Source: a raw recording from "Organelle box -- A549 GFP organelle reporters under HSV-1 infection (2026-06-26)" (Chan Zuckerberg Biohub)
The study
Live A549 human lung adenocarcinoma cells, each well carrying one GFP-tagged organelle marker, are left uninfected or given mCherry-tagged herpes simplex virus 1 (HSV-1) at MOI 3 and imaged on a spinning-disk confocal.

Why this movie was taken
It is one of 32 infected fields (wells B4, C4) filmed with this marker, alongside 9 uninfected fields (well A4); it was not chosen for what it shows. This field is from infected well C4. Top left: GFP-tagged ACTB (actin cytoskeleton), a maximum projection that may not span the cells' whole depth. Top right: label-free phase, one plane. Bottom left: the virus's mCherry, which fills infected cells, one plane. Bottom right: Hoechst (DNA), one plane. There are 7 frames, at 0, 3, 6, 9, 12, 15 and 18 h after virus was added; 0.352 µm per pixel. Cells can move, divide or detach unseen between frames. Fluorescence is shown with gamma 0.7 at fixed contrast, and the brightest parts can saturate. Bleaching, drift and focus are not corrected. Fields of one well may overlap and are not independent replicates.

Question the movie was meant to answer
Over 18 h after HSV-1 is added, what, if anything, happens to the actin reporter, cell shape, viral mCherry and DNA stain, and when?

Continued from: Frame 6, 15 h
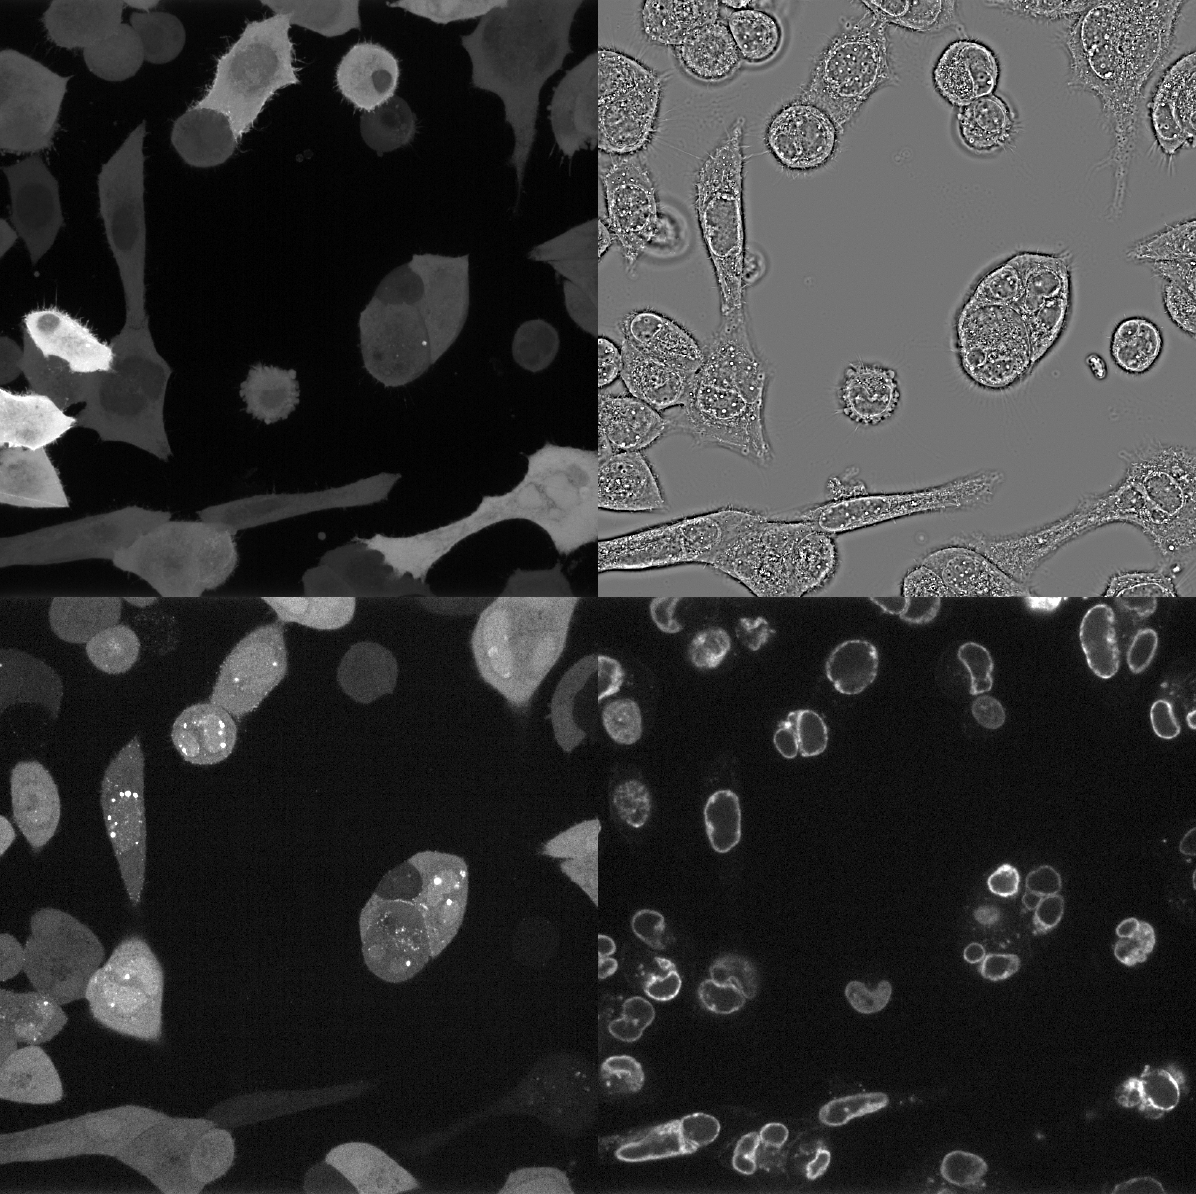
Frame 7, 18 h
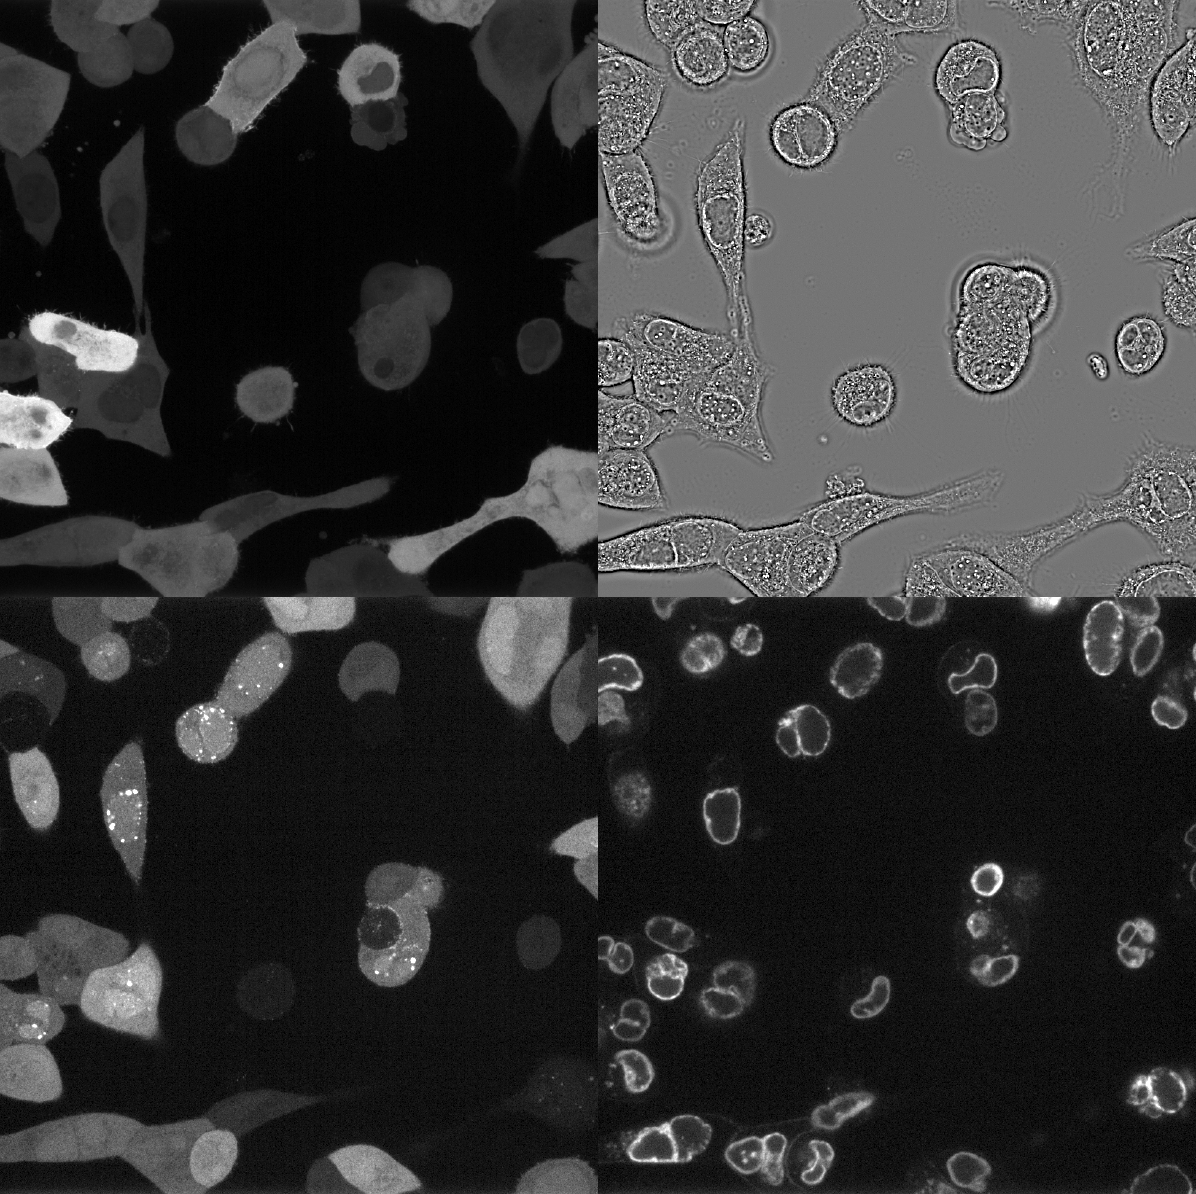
Late-starting cells continue to enter the infection programme while most early-infected ones hold their mCherry within about 20% of the 15 h level, so expression is probably nearing a plateau in them. The central cell that blebbed from 6 to 15 h becomes a smooth sphere, gains faint mCherry and shows a curved nucleus with a Hoechst rim. Its long blebbing therefore probably reflected reversible cortical contraction rather than death. Conversely, the dark round cell of the upper pair now starts blebbing with little mCherry, while its partner's rimmed nucleus, already waisted at 15 h, bends further into a dumbbell.

The central island loses its smooth ellipse as its right-hand cell draws up into a rounded lobe. The boundary that separated this cell from the lower one is no longer visible, and mCherry runs between them, so they may have fused, although one may simply overlie the other. A dim sphere edged by puncta, holding a small Hoechst-positive body, now sits within the brighter mCherry, perhaps one cell engulfing another; overlap remains possible here too.

The spiky left cell elongates and smooths, and the lower-right cell's fan-like tip withdraws into a blunt end, suggesting fewer protrusions. GFP-ACTB stays largely diffuse. Most infected cells remain intact at 18 h, without visible mass lysis.

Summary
HSV-1 delivers its genome to the nucleus, expresses genes in sequence and builds replication compartments that displace host chromatin. Here A549 cells began mostly flat, without detectable viral mCherry. Cell cover fell from 68% of the field at 0 h to 57% at 3 h and 40% at 6 h as cells contracted and separated, then stayed there. Three uninfected fields instead filled in, from about 45-55% to 85-95%, with no mCherry and no marginated nuclei, while infected fields in both wells contracted. Faint mCherry appeared at 6 h in about a dozen cells and spread from about a fifth of the cell area to two fifths at 9 h, three quarters at 12 h and over four fifths by 15 to 18 h; most early-infected cells neared a plateau. A few nuclei showed Hoechst rims at 6 h, and marginated chromatin was common by the end. Individual shapes diverged after 6 h: some cells re-spread or elongated, others stayed round, blebbed or compacted. GFP-ACTB stayed mainly diffuse, with no sustained gain of stress fibres. Cells entered the visible programme hours apart despite MOI 3. Unequal dose, entry or host-cell state could explain this, and onset differences above 3 h are known at MOI 5 (PMC5671993); the latest cells might also have been infected by progeny virus. Most infected cells remained intact at 18 h.

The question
Largely answered. Viral mCherry is absent at 0 and 3 h, first visible at 6 h, and stronger and more widespread through 18 h. Hoechst goes from textured to marginated in some nuclei at 6 h and in most by 15 to 18 h; uninfected nuclei do not do this. Contraction starts by 3 h, before detectable mCherry, and is complete as a population change by 6 h. Its absence from uninfected fields ties it to the infected wells, probably to virus, though all controls come from one well and the movie does not show the mechanism. Not every rounded cell need be viral: one at the lower right was probably in mitosis at 3 h. GFP-ACTB redistributes with cell shape without a consistent infection-specific rearrangement; fine or basal actin changes could be missed. 3 h sampling limits timing.

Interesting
1. Chromatin margination can precede visible mCherry. A compact upper-left cell had a rimmed nucleus at 9 h with mCherry at or barely above background, then clear mCherry at 12 h. In the round cell of the central island, rim and trace mCherry instead appeared together at 12 h. Replication compartments and margination develop together in other cells (PMC6832731), so reporter accumulation may lag. Moderate confidence, given single-plane imaging. Test by labelling ICP8 or viral DNA in z-stacks, with and without a viral polymerase inhibitor.

2. Contraction is reversible in single infected cells although the population does not recover its area. The top-centre cell rounded at 6 h, then spread while mCherry rose; the central cell blebbed from 6 to 15 h, then became smooth at 18 h with mCherry. Cortical tension may vary independently of viral output. The shape changes are clear; their cause is not. Test with minute-scale imaging of myosin II and actin, with ROCK inhibition.

3. Neighbouring cells appear to merge. At the left, one cell at background and one positive at 6 h shared an outline and nearly equal mCherry at 9 h, with two lobed nuclei persisting. Viral fusion is plausible; overlap is not excluded. The lower-right pair also merged, but may be sisters that failed to separate. Moderate confidence. Test with mixed cytoplasmic labels and frequent z-stacks.

